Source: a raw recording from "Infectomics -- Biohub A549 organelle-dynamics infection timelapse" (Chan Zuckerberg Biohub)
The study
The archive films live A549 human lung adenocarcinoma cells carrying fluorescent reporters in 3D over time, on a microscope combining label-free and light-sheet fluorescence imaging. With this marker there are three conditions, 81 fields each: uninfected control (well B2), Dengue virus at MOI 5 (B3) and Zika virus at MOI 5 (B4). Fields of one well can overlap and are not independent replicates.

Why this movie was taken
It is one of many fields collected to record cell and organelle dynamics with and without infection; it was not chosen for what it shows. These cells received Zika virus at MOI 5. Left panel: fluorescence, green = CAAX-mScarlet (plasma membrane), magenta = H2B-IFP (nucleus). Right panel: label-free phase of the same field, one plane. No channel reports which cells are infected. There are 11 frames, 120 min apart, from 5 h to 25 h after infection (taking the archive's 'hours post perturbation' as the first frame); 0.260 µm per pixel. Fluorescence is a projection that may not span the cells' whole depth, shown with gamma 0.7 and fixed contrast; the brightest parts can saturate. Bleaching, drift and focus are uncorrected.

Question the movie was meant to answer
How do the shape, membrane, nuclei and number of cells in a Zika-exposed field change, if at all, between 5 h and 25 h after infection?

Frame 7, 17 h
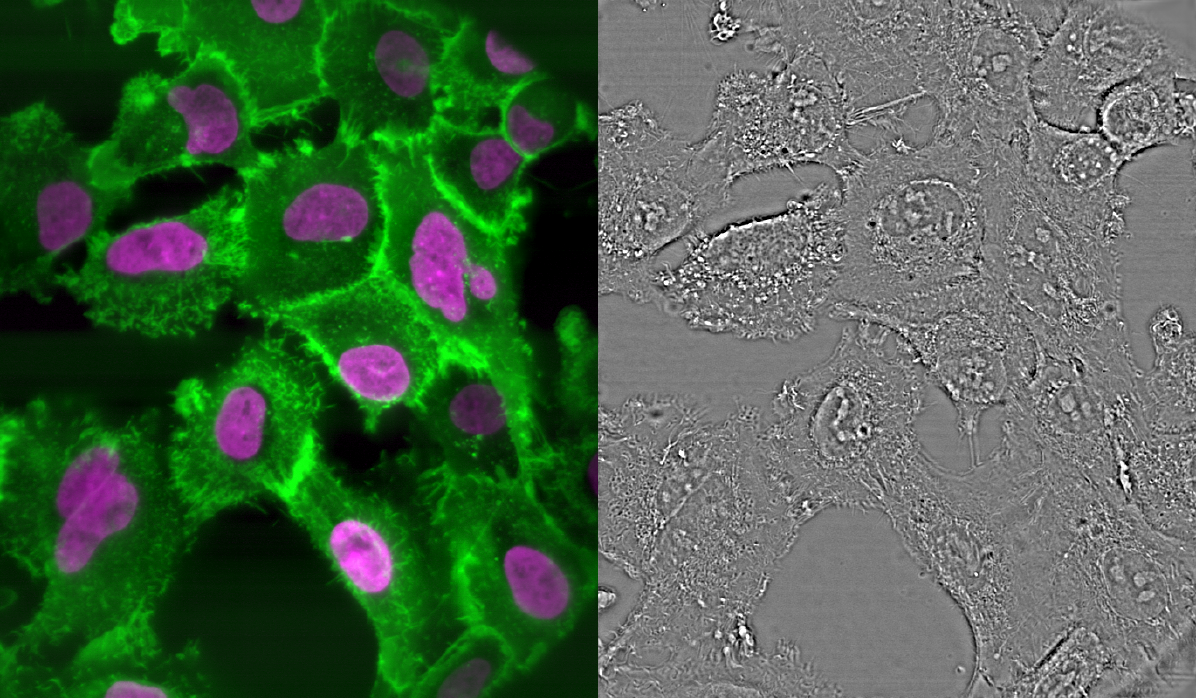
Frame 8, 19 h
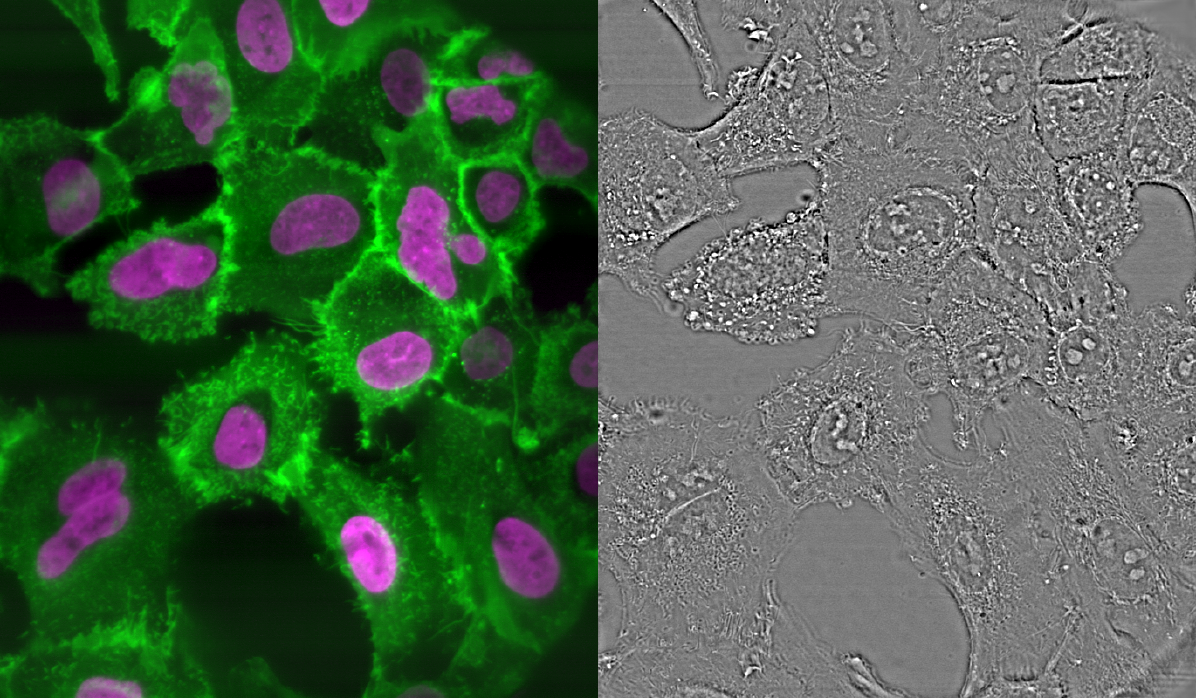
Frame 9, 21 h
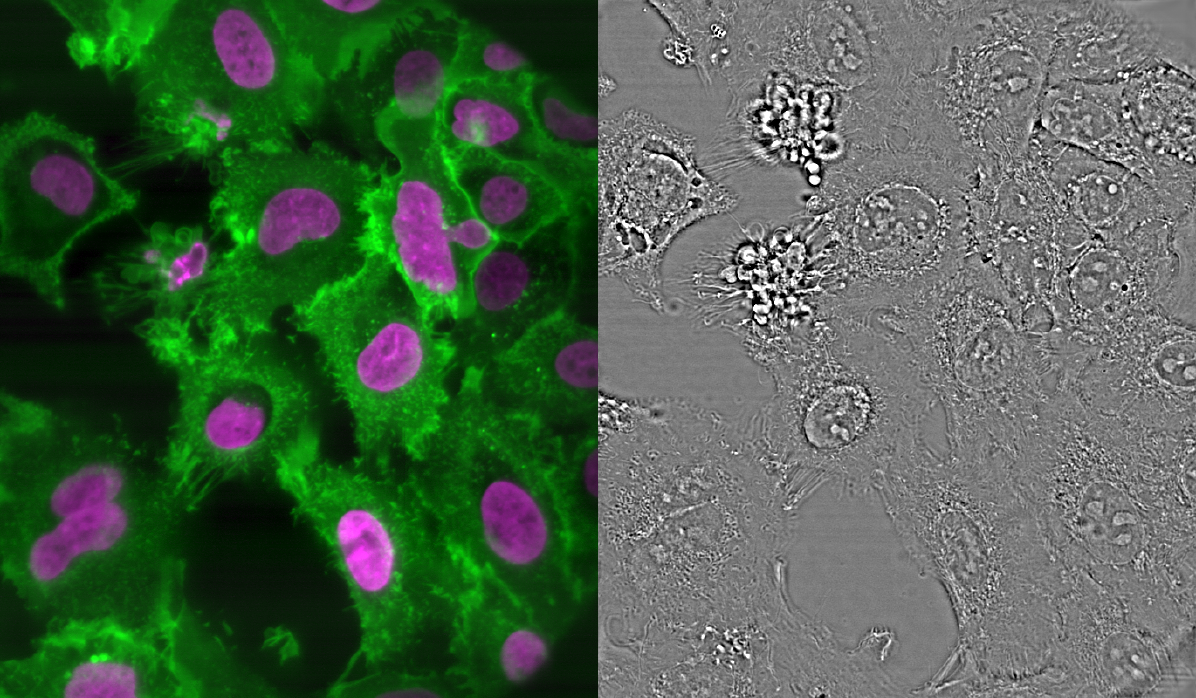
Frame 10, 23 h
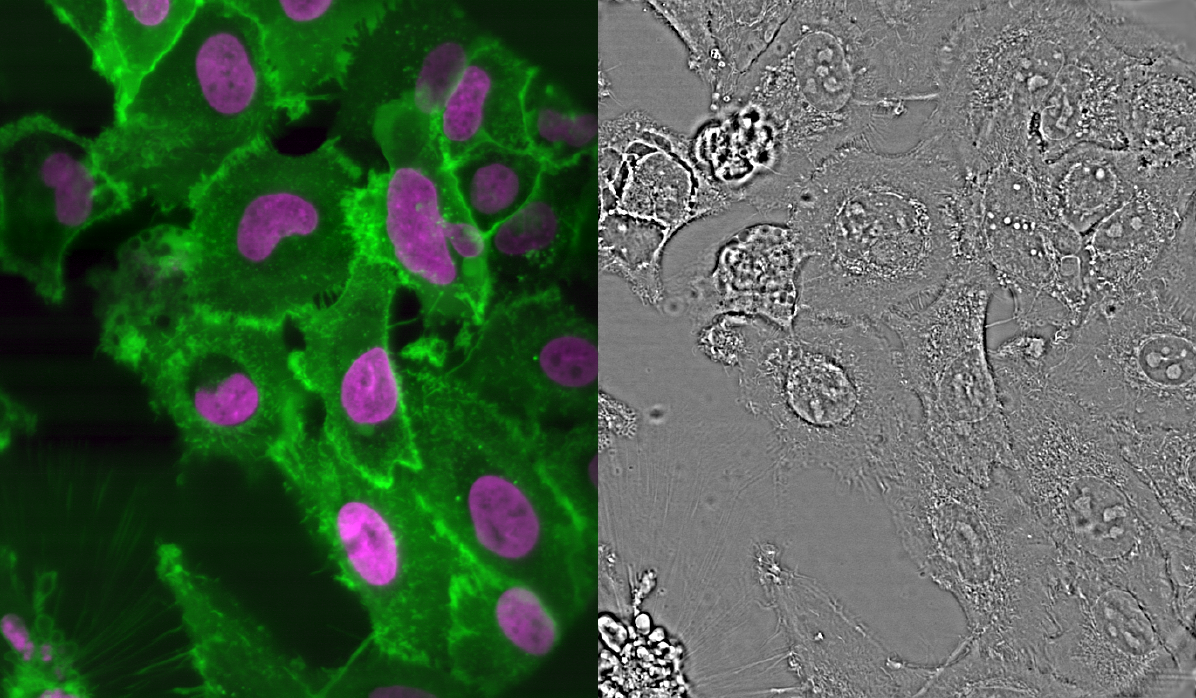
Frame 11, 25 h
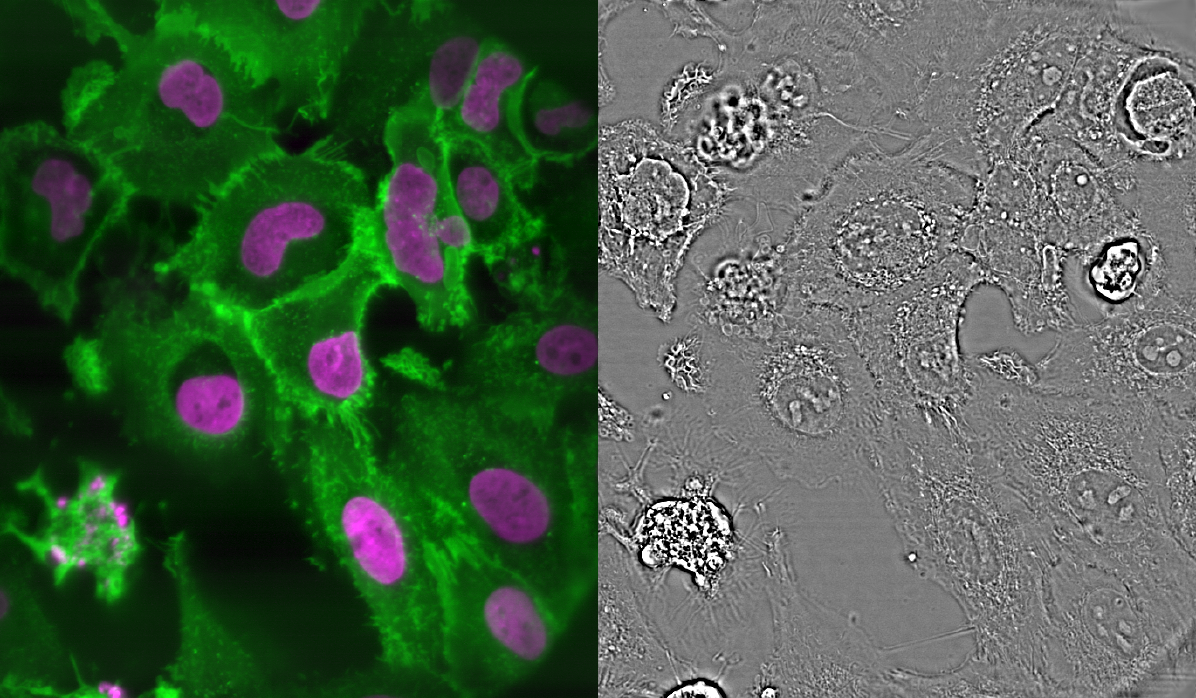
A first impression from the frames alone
Marker-free juxtanuclear zone grows steadily and flattens the nucleus in a cell that stays spread. Seen: from 19 to 25 h a zone lacking CAAX and H2B enlarges beside the nucleus. Zone and chromatin together form one smooth disc with a sharp phase rim and a granular interior, and chromatin curves around the zone. The earlier notes measured roughly a doubling. Known: flaviviruses remodel ER and cytoskeleton into juxtanuclear factories that can indent nuclei. Similar zones exist here at 5 h and in control, so presence means little. The unexplained part is sustained one-way growth in an attached cell. Inference: an expanding organelle or replication compartment, a vacuole, or a swollen perinuclear space.

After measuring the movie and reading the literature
Grainy zone dents a nucleus, infected or not
In one cell from a Zika-treated well, a grainy patch beside the nucleus grew and dented it, but one uninfected cell showed the same thing with a larger patch and its nucleus then became round again, so the virus is not needed for it.

The tests that would settle this, stains for viral or organelle markers and the z-stack, cannot be run on these movies. What follows concerns one target cell and one close control match.

The zone is real. From 19 to 25 h a patch poor in membrane and histone signal sits above the nucleus of a spread cell below the corpses. Its area is 35, 38, 89, then 92 µm², a step between 21 and 23 h rather than steady growth; early values depend on threshold. The same cell carried about 92-105 µm² at 9 h, which shrank before returning, so growth is not one-way over the movie. The nucleus is concave at 23 h but only flat-sided at 25 h, when its area rebounds. The shared rim holds at 21-23 h, not at 25 h.

The strongest evidence against an infection-specific reading is one cell in 1 of 2 uninfected movies. Its dark cap went from 54 to 122 to 188 to 189 µm² over 13-19 h while the nucleus became horseshoe-shaped (solidity 0.842); at 21 h the nucleus was round. Against this comparison, the cap was already 114 µm² at 11 h, so part of the growth is a rebound, and a dark ring remained at 21 h. Nuclear shape recovered; loss of the zone is not shown. Membrane and histone levels match the target, but the target zone is grainier in phase. One neighbour in the Zika field also lost a strong dent between 9 and 13 h.

Granularity argues against a single vacuole. Organelle-rich cytoplasm around centrosome and Golgi is likely but inferred, as is any pushing on the nucleus. The projection could contribute: it may miss part of the depth, and integrated histone signal fell through 23 h then rose 1.55-fold. The zone persists after that recovery, so depth alone is a poor account, though not excluded.

Population counts do not decide the matter. Growth windows show no Zika excess, but include halos. Dark dents occur in 61 of 403 Zika, 39 of 313 control and 30 of 120 Dengue nucleus-frames; these include lobed and overlapping nuclei and repeated cells, so the slightly higher virus-well rates are neither dismissed nor trusted.

The nearest paper opened, PMC10754076, describes perinuclear Zika compartments of this size and timing, yet similar areas for matched regions in uninfected cells. Area and position therefore cannot identify a viral structure. The record has no paper. The narrow conclusion is that infection is not required for such a zone and dent; whether this particular cell's zone holds virus is untested.

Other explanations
1. Perinuclear Zika replication compartment (about 15%). For: timing and size fit (50-300 µm², rising from 16 h, PMC10754076); coarser grain than the control. Against: the control cell does it larger; the target had zones at 5-9 h; that paper reports similar area for matched regions in uninfected cells. The deciding test, staining for viral protein, dsRNA or ER, cannot be run here.

2. Nucleus tilting or partly leaving the projected depth (about 12% as main cause; plausible contributor). For: integrated H2B fell 1206, 1098, 977, 960 over 17-23 h, then rose 1.55-fold in one interval (98th percentile of 384 tracked steps 1.49, some tracks possibly mislinked); faint H2B over the zone in frame 9. Against: at 25 h H2B has recovered yet the zone is at its largest. The z-stack needed to exclude it is not available.

3. Single vacuole or swollen perinuclear space (under 5%). Against: the most granular region measured in this cell.

4. Bleaching or segmentation (under 5%). Against: visible by eye in raw frames.

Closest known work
PMC10754076 (opened, passages), nearest: live imaging of perinuclear ER-rich Zika compartments, 50-300 µm², from 16 h. Same: place, size, timing. Differs: defined by ER density and viral proteins, time-lapse in HeLa; matched regions in uninfected cells have similar area (about 22% of the cell), the difference being ER content (26.7% against 50.9%). What is left: a label-free dent-and-recovery sequence in one uninfected A549 cell, and one similar cell in a Zika well.
PMC10766649 (opened, passages): Zika gathers actin, tubulin, vimentin and ER near the nucleus at 24 h, fixed cells.
PMC7290758 (opened, keyword search with no match for nuclear indentation): Golgi-centrosome arrangement over the cell cycle.
PMC3447744 (opening only): kidney-shaped nucleus around a juxtanuclear body in cytomegalovirus infection.
PMC11853475 (opening only): juxtanuclear Golgi and recycling compartments in uninfected cells.

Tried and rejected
Growth windows across six movies: Zika 3/20, 2/7, 7/24; control 9/19, 2/8; Dengue 0/0. It finds both the target and the control match, but visual checks showed diffuse halos without dents among the hits, and windows overlap.

Dark-dent count, added for this check: Zika 61/403 nucleus-frames (20/123, 20/139, 21/141), control 39/313 (14/165, 25/148), Dengue 30/120. It finds the target at frame 10 and the control match at frames 7-8, but not the target's flat-sided frame 11, and the gallery contains many lobed, blebbed or overlapping nuclei. Zika is slightly above control (15% against 12%) and Dengue higher (25%), which leans against my reading; nucleus-frames are repeated cells from one well each, so neither a difference nor equality is established.

Outlines for the main field's kidney-shaped nucleus leaked, discarded. The neighbour's H2B drop at 9 h was partly loss of a second chromatin piece in segmentation, not used.

